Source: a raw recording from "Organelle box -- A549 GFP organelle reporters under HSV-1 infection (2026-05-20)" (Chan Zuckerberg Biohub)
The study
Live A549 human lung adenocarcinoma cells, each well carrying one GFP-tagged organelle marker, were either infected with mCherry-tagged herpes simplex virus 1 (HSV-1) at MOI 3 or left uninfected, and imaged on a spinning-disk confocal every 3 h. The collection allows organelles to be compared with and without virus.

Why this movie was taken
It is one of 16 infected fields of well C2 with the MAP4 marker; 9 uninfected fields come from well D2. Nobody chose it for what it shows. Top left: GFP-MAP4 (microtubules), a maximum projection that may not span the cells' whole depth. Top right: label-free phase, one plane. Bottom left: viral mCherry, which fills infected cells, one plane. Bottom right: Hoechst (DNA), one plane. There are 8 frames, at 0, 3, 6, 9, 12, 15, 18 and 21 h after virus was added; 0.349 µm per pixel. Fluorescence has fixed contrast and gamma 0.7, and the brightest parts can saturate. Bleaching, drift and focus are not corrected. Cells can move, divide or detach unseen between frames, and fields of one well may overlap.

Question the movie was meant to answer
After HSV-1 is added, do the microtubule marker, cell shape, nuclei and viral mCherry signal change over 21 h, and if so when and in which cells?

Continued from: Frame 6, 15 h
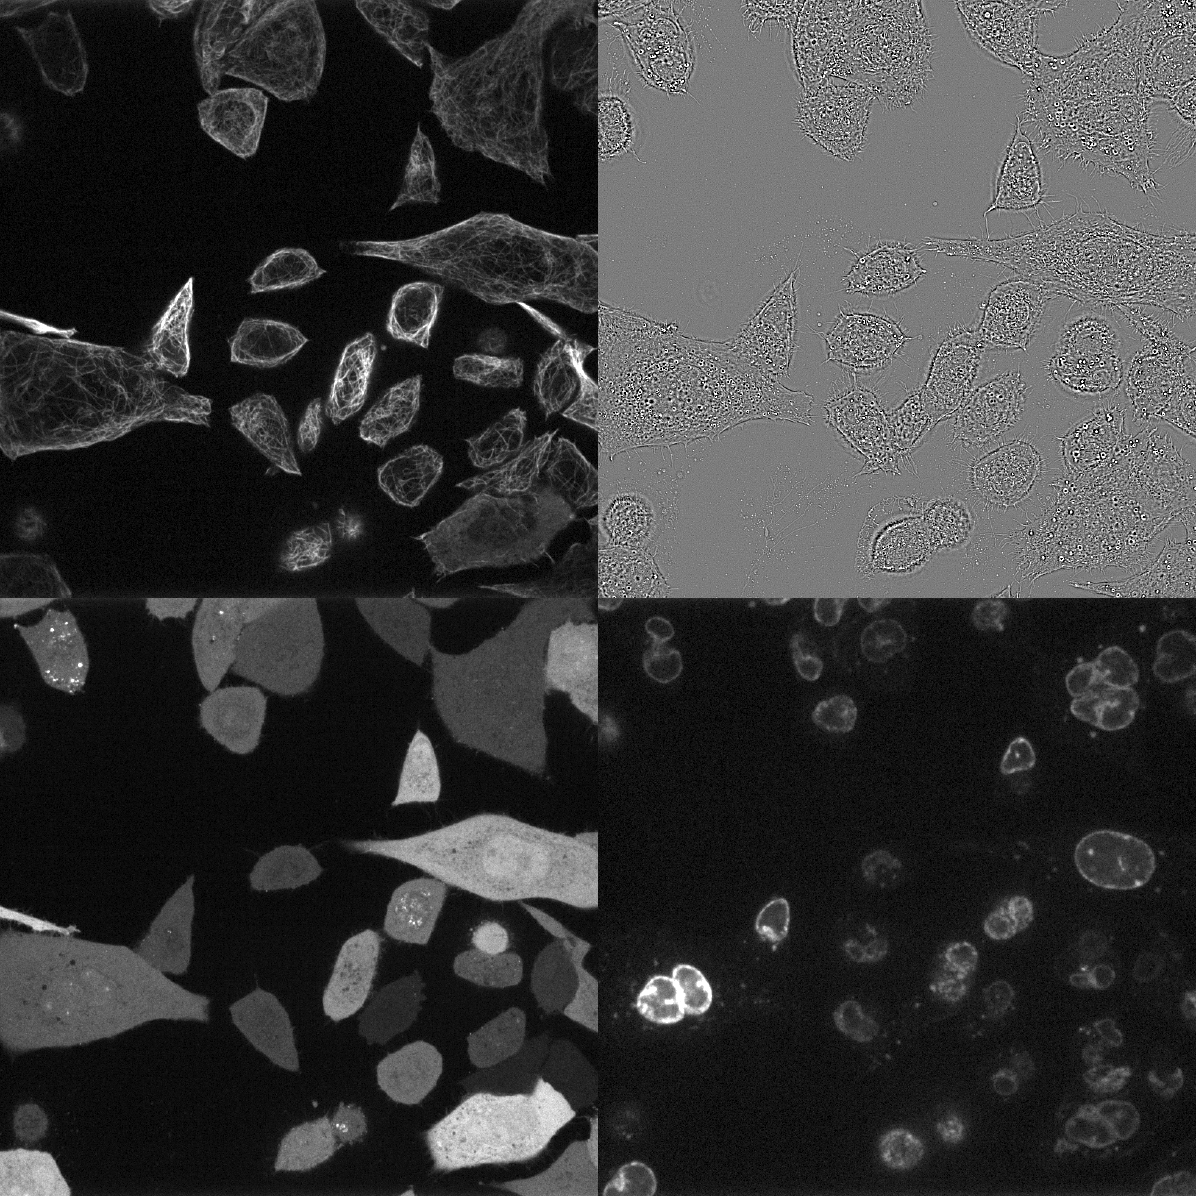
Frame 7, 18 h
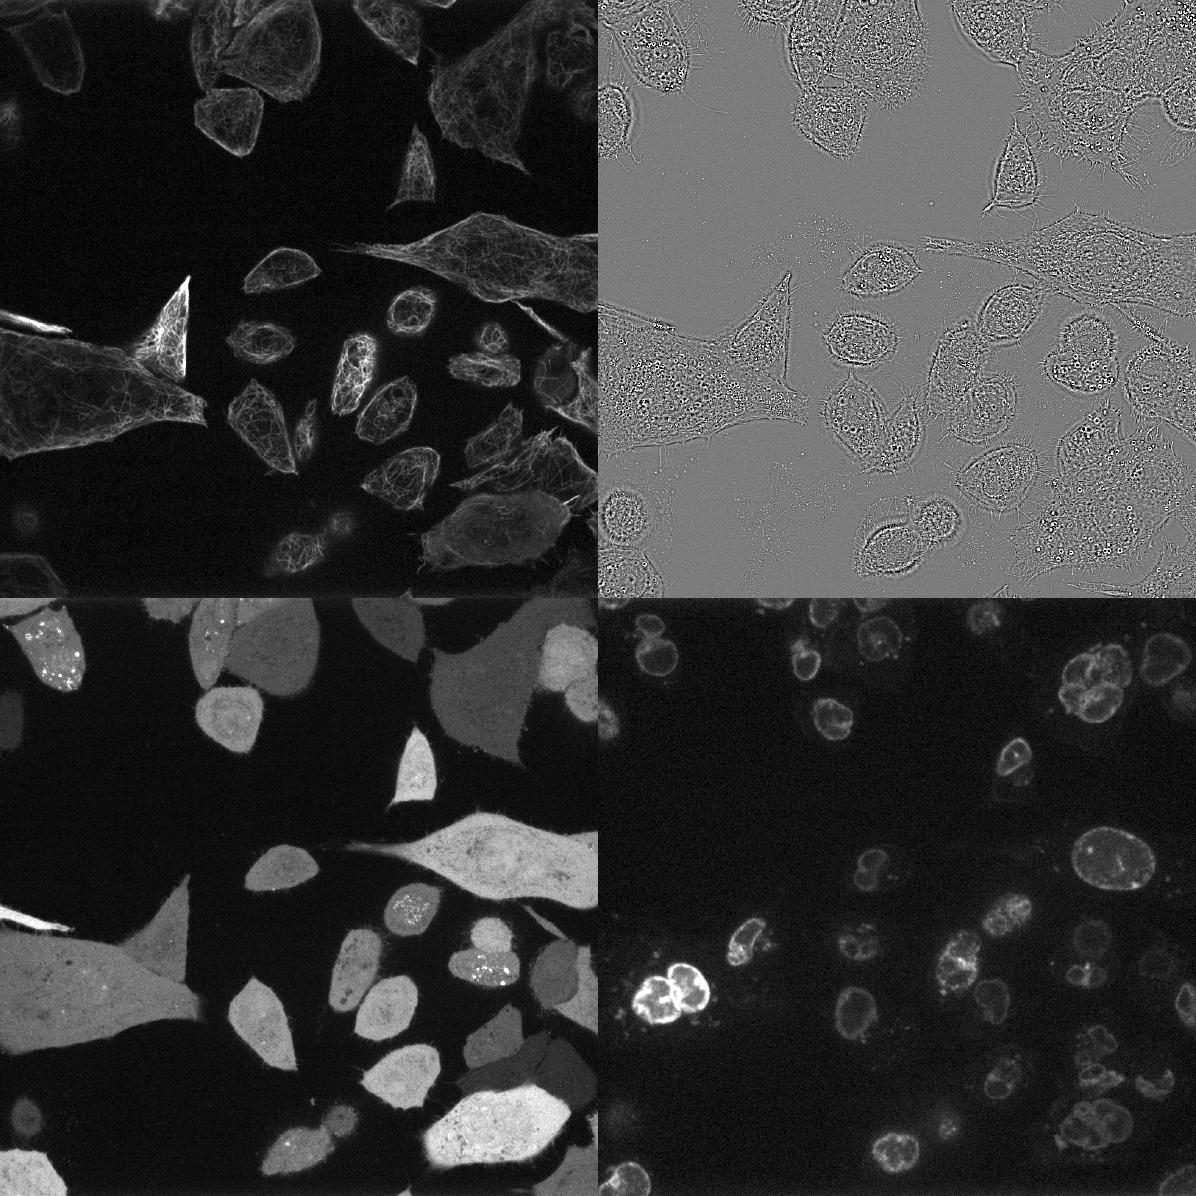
HSV-1 gene expression is accelerating among the central island's late cells. The tapered cell is now strongly mCherry-positive, and its faint neighbour has caught up with it within 3 h. Their nuclei have enlarged into Hoechst-poor spaces with continuous rims, consistent with replication compartments pushing host chromatin outward. At least two island cells still look mCherry-negative; one has contracted and has patchy chromatin, so it could be at an earlier stage of infection, or stressed.

In the MAP4-rich cell touching the giant, the rimmed nucleus has shifted toward the giant and become narrow and bent amid dense filaments. Cytoskeletal forces may be deforming it, though the cause is unproven.

The lower-edge cell's MAP4 remains largely diffuse, strengthening the case for lasting reorganisation there, and a rounded cell near the right edge now looks similar with only moderate mCherry. The tight pair's upper cell shows filaments again, so its loss at 15 h was probably rounding out of the projection. Its partner has gained bright mCherry puncta, possibly aggregates or vesicles.

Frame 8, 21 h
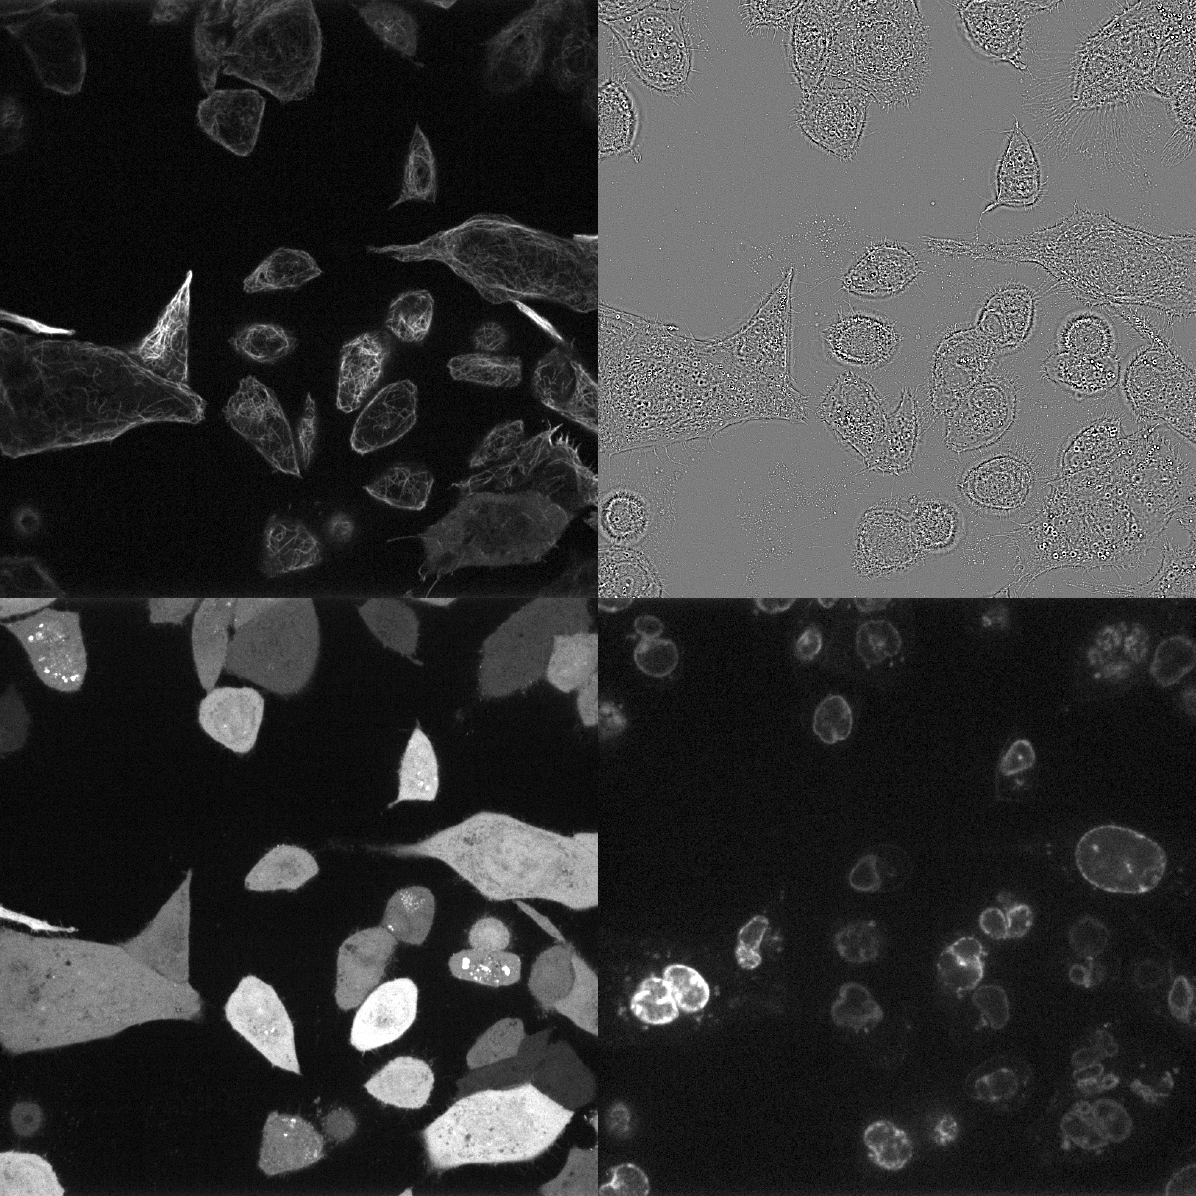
The infected cells are now diverging: some still accumulate reporter while others retract. In the central island, the tapered cell and its once-faint neighbour brighten further, and the neighbour is now the brightest cell body in the field despite its late start. At least two island cells, one with a patchy nucleus, remain mCherry-negative at 21 h, so altered chromatin there may be stress or infection below detection.

The large upper-right cell has pulled in its broad margin, leaving radial retraction fibres, and its clustered nuclei now appear as many small Hoechst-bright patches. Failing adhesion and late chromatin disruption probably explain this. Rounding may also have lifted this cell, although an adjacent nucleus keeps a sharp rim in the same plane. Its mCherry stays moderate, so damage does not track reporter level.

The lower-edge cell keeps diffuse MAP4 as its margin becomes ragged, whereas the spindle cell retains filaments, densest along its edges, and the island's brightest cell still has a clear filament mesh although its mCherry exceeds the lower-edge cell's. The tight pair's lower cell now has larger mCherry bodies, suggesting its puncta have merged or grown. Microtubule loss is thus selective, while nuclear remodelling is widespread. Uninfected nuclei at the same age stay textured, and some of those cells are dividing, whereas I see no mitotic figure here; both differences fit infection.

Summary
HSV-1 takes over these A549 cells asynchronously, contracting them and remodelling their nuclei more consistently than their microtubules. In other work, capsids use microtubules to reach the nucleus, where replication compartments expand, enlarge the nucleus and push host chromatin to its edge (PMC5378911). Here, cells contract and separate by 3-6 h, mostly before clear mCherry. Three cells are barely positive at 3 h, a minority clearly so at 6 h, most by 12 h, and island cells continue switching on at 15-18 h. Nuclei change from textured ovals to Hoechst-poor spaces with bright rims and internal strands, starting in some cells at 6 h and widespread by 12-15 h. Replication compartments probably cause this, although no viral replication protein was labelled.

MAP4 filaments bend, regroup and often gather at cell margins, but most cells keep them. The lower-edge cell is the clearest exception, with lasting diffuse MAP4 from 15 h. By 21 h the upper-right cell has retracted and its chromatin is patchy, while other cells keep accumulating reporter.

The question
Yes, for most of it, with the uninfected fields as reference. Viral mCherry is clearest: none at 0 h, a trace in three cells at 3 h, about a sixth of the cell-covered area at 6 h, half at 9 h and 85-90% at 12 h; at least two island cells lack it at 21 h. Cells contract: MAP4-covered area falls from about 71% to 52% of the field by 6 h and 44% by 21 h. Two other infected fields shrink too, whereas three uninfected fields stay spread and gain nuclei, with mitotic figures. Contraction thus goes with infection but precedes and does not scale with the reporter. Rimmed, Hoechst-poor nuclei fill all three infected fields by 12 h and are absent from the uninfected ones. Filament loss is selective: compare the lower-edge and spindle cells at 15 and 21 h. Median nuclear Hoechst halves by 6 h here and in two other infected fields but falls far less in uninfected ones, so bleaching alone is unlikely; rounding out of the single plane could contribute. MAP4 brightness is less secure because the uninfected GFP images vary in focus. All infected fields come from one well and all uninfected ones from another, so well effects are not excluded.

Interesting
1. Onset time does not predict reporter level. One upper-margin cell positive at 6 h stays dim, while an island cell barely positive at 15 h is about eight times brighter than it at 21 h. Cell state or the number of viral genomes that start replicating may set the rate. The contrast is clear, the cause unknown; measure single-cell traces alongside genome counts by FISH.

2. The lower-edge cell loses distinct MAP4 filaments between 12 and 15 h without losing total MAP4, yet an island cell with more mCherry at 21 h keeps its mesh. Cytoplasmic ICP0 dismantles microtubules in Vero cells (PMC2882321), so this may be a late or variable step in A549 cells; GFP-MAP4 might also stabilise the filaments. I am confident of the difference, but it rests on few cells: one cell in another infected field is similarly diffuse. Co-image tubulin and ICP0 with MAP4, and test taxol.

3. At least two island cells lack mCherry at 21 h, and one has contracted with patchy chromatin. MOI 3 predicts about 5% of cells uninfected if infection is random, but silenced infection, delayed expression, stress or signals from infected neighbours could also explain them. Confidence is low; stain for ICP4 and ICP8, detect viral genomes, and follow such cells for longer.

